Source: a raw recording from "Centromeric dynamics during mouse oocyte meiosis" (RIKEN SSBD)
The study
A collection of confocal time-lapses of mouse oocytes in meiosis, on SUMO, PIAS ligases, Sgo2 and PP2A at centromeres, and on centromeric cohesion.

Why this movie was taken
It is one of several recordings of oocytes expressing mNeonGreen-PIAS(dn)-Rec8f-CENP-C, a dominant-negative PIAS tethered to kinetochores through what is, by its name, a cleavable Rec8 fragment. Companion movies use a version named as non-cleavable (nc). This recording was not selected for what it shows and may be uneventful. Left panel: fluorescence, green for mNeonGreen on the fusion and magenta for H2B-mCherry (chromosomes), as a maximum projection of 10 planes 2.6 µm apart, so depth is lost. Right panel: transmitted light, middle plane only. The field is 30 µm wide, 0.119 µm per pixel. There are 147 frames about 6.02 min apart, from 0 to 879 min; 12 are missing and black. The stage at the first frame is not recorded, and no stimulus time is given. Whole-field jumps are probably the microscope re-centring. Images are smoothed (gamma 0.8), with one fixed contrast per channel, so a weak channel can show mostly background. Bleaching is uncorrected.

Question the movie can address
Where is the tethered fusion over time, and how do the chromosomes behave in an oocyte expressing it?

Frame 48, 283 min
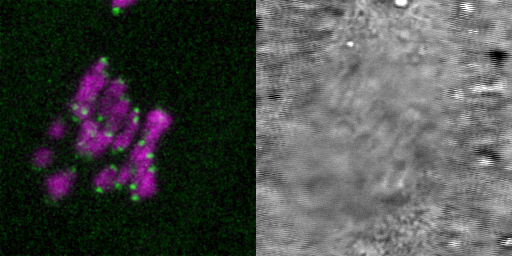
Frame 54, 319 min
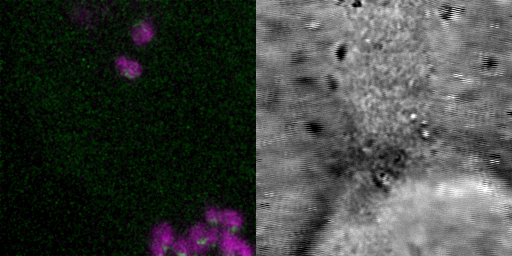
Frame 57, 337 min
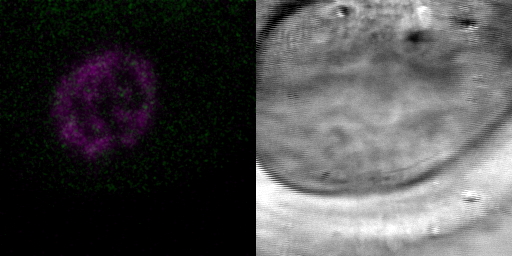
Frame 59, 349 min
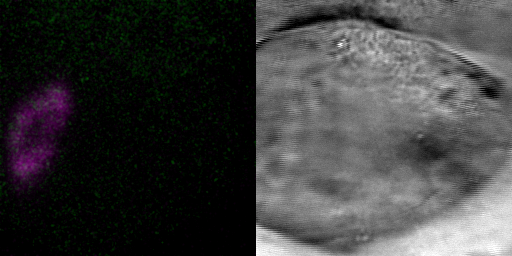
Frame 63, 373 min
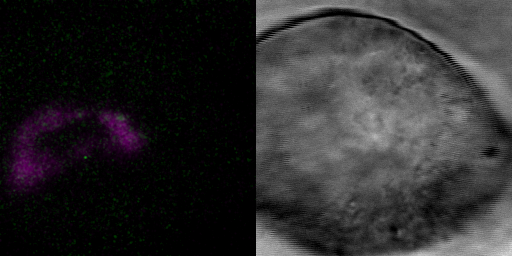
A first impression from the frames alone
Anaphase I about 5 h after germinal vesicle breakdown, with no tight plate and one bivalent outside the group. Seen: at 247-301 min the bivalents are staggered, and one body repeatedly lies apart beyond the end of the set. The sets part between 307 and 313 min, when an apparent bivalent is still about 4 µm out. A body with about half its H2B signal then lies just poleward of one set. Known: mouse oocyte checkpoint control tolerates a few misaligned chromosomes, and 7-9 h is usual; three companions took about 7-8 h and a fourth did not divide. Inference: the checkpoint may have been satisfied or weakened early in this cell. If the half-signal body is one homologue of the outlier, that bivalent separated while uncongressed. Ordinary variation between oocytes fits too, and all companions carry a tethered fusion.

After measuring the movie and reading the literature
Early egg division with one chromosome pair misplaced
One mouse egg cell split its chromosomes about five hours after its nucleus broke down, about 1.4 hours sooner than the fastest of four dividing sister recordings, while one chromosome pair still sat far from the group, towards one end of the division axis.

Before the first meiotic division a mouse oocyte should line up 20 bivalents midway along the spindle. Here one oocyte of the five that divide separated its chromosomes early with one bivalent left out; the other four show neither feature. Checkpoint state, spindle position and the effect of the fusion itself are untested: there is no marker, z-stack or fusion-free control.

What is seen. Kinetochore signal rises at 17 min, just after the nucleus breaks down, and the sets are apart at 313 min, 4.9 h later. One body stays outside the group in frames 40-52, with the H2B signal of one bivalent when wholly in view (47-54k, against 45-55k for a free neighbour). At 307 min it lies 3.8 um from the set and 14.3 um from its centre, straight along the coming division axis. A maximum projection hides depth but cannot create that in-plane offset. In the last 12 frames of the four dividing companions no body is more than 1.6 um from its neighbours or, if detached, more than 11.1 um out; here it is 3.8-7.0 um and 14-15.5 um in frames 46-52.

What speaks against a strong reading. The gap was closing, from 7.0 to 3.8 um in half an hour, so the bivalent may have been moving in. The frame edge cuts it in most frames. The body of 0.44 signal at 313 min fits one homologue, but its green focus is on the wrong side for a simple continuation, and its partner is lost. The two sets' H2B cannot tell 20:20 from 21:19. A loose plate is not special to this cell.

Timing in the companions is 6.3, 6.8, 7.4 and 7.7 h; the fifth does not divide in about 13 h. Three of them carry the same construct, so the fusion does not generally speed division.

What it means. Published work states that misaligned bivalents do not stop mouse anaphase I (PMC3898714), though one bivalent can delay half-sized oocytes. Early anaphase with misalignment follows MPS1 inhibition. Known tolerance plus variation between oocytes explains this cell; a checkpoint effect of the tethered PIAS remains possible at about 7%. Left as new is only a single example under this construct. The source paper was not found and the record has no text.

I judge this an accurate observation of a known behaviour, of low interest until anaphase times and misaligned bivalents are counted in matched oocytes with and without the fusion.

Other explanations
1. Checkpoint weakened by the tethered PIAS (about 10%). For: Mad2 or MPS1 loss speeds anaphase, and MPS1 inhibition also raises misalignment. Against: 3 of 4 dividing-or-not oocytes with this same construct take 6.3-7.7 h; the non-cleavable pair 7.4 h or no division. Needs a fusion-free control; cannot be run here.

2. Ordinary variation in oocyte, batch or culture (about 70% for the timing). For: the four dividing companions span 1.4 h. Against: 4.9 h is 1.4 h below the fastest of them. The two movies of the same day (160701) are non-cleavable, so day and construct cannot be separated.

3. Outlier aligned but displaced by projection (under 10%). Against: in-plane offset along the division axis is 14.3 um, which a maximum projection cannot create.

4. Half-signal body is a leading dyad of the main set, and the outlier left the field or plane (about 30%). For: focus on its outer side; field jumps. Against: nothing full-size at the expected place, inside the field.

5. Wrong clock (under 5%). Nucleus and nucleolus visible at frame 1, kinetochore signal by frame 4.

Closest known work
Nearest: PMC3898714 (opened) states that MI is unaffected by rare achiasmatic chromosomes or misaligned bivalents and that the MI checkpoint response to a few is weak; control PBE 9 h 22 min. Same: division despite a misaligned bivalent. Differs: not early, no fusion. Left as new: only that one cell shows both early timing and a polar bivalent under this construct.

PMC12214816 (opened): MPS1 inhibition or MAD2 removal speeds anaphase I; MPS1 inhibition also causes misalignment (>5 um from the equator). Same pair of features, by deliberate inhibition.

PMC3220673 (opened): one bivalent delays cyclin B1 loss in half-oocytes; checkpoint disruption speeds anaphase by 2-4 h. Points the other way, in half-volume cells.

PMC2082075 (opened): control PBE 7.5-9.5 h after GVBD; Mad2 +/- 33 min faster.

PMC5342138 (opened): Spc24 depletion gives early extrusion and misalignment; 14.5% of controls misaligned at MII.

PMC4507009 (opened): 0/167 young BDF1 oocytes missegregated in MI.

PMC5612927 (abstract only): Mps1 and Bub1 kinase activity needed for centromeric Sgo2.

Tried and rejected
Spread of the set as proof of poor alignment: L42 and L44 are as wide in projection. H2B totals to decide 20:20 or 21:19: lower set cut by the frame edge, totals vary by about 10% between frames. Unusually large polar body: circle fits 27-31 um, companions not measured, no claim. Following homologues into frame 54: two bodies of 27k and 30k cannot be linked to frame 53; 55-56 are not usable. Faint nucleus and scattered chromosomes in frames 57-128 are probably in the polar body; not used.

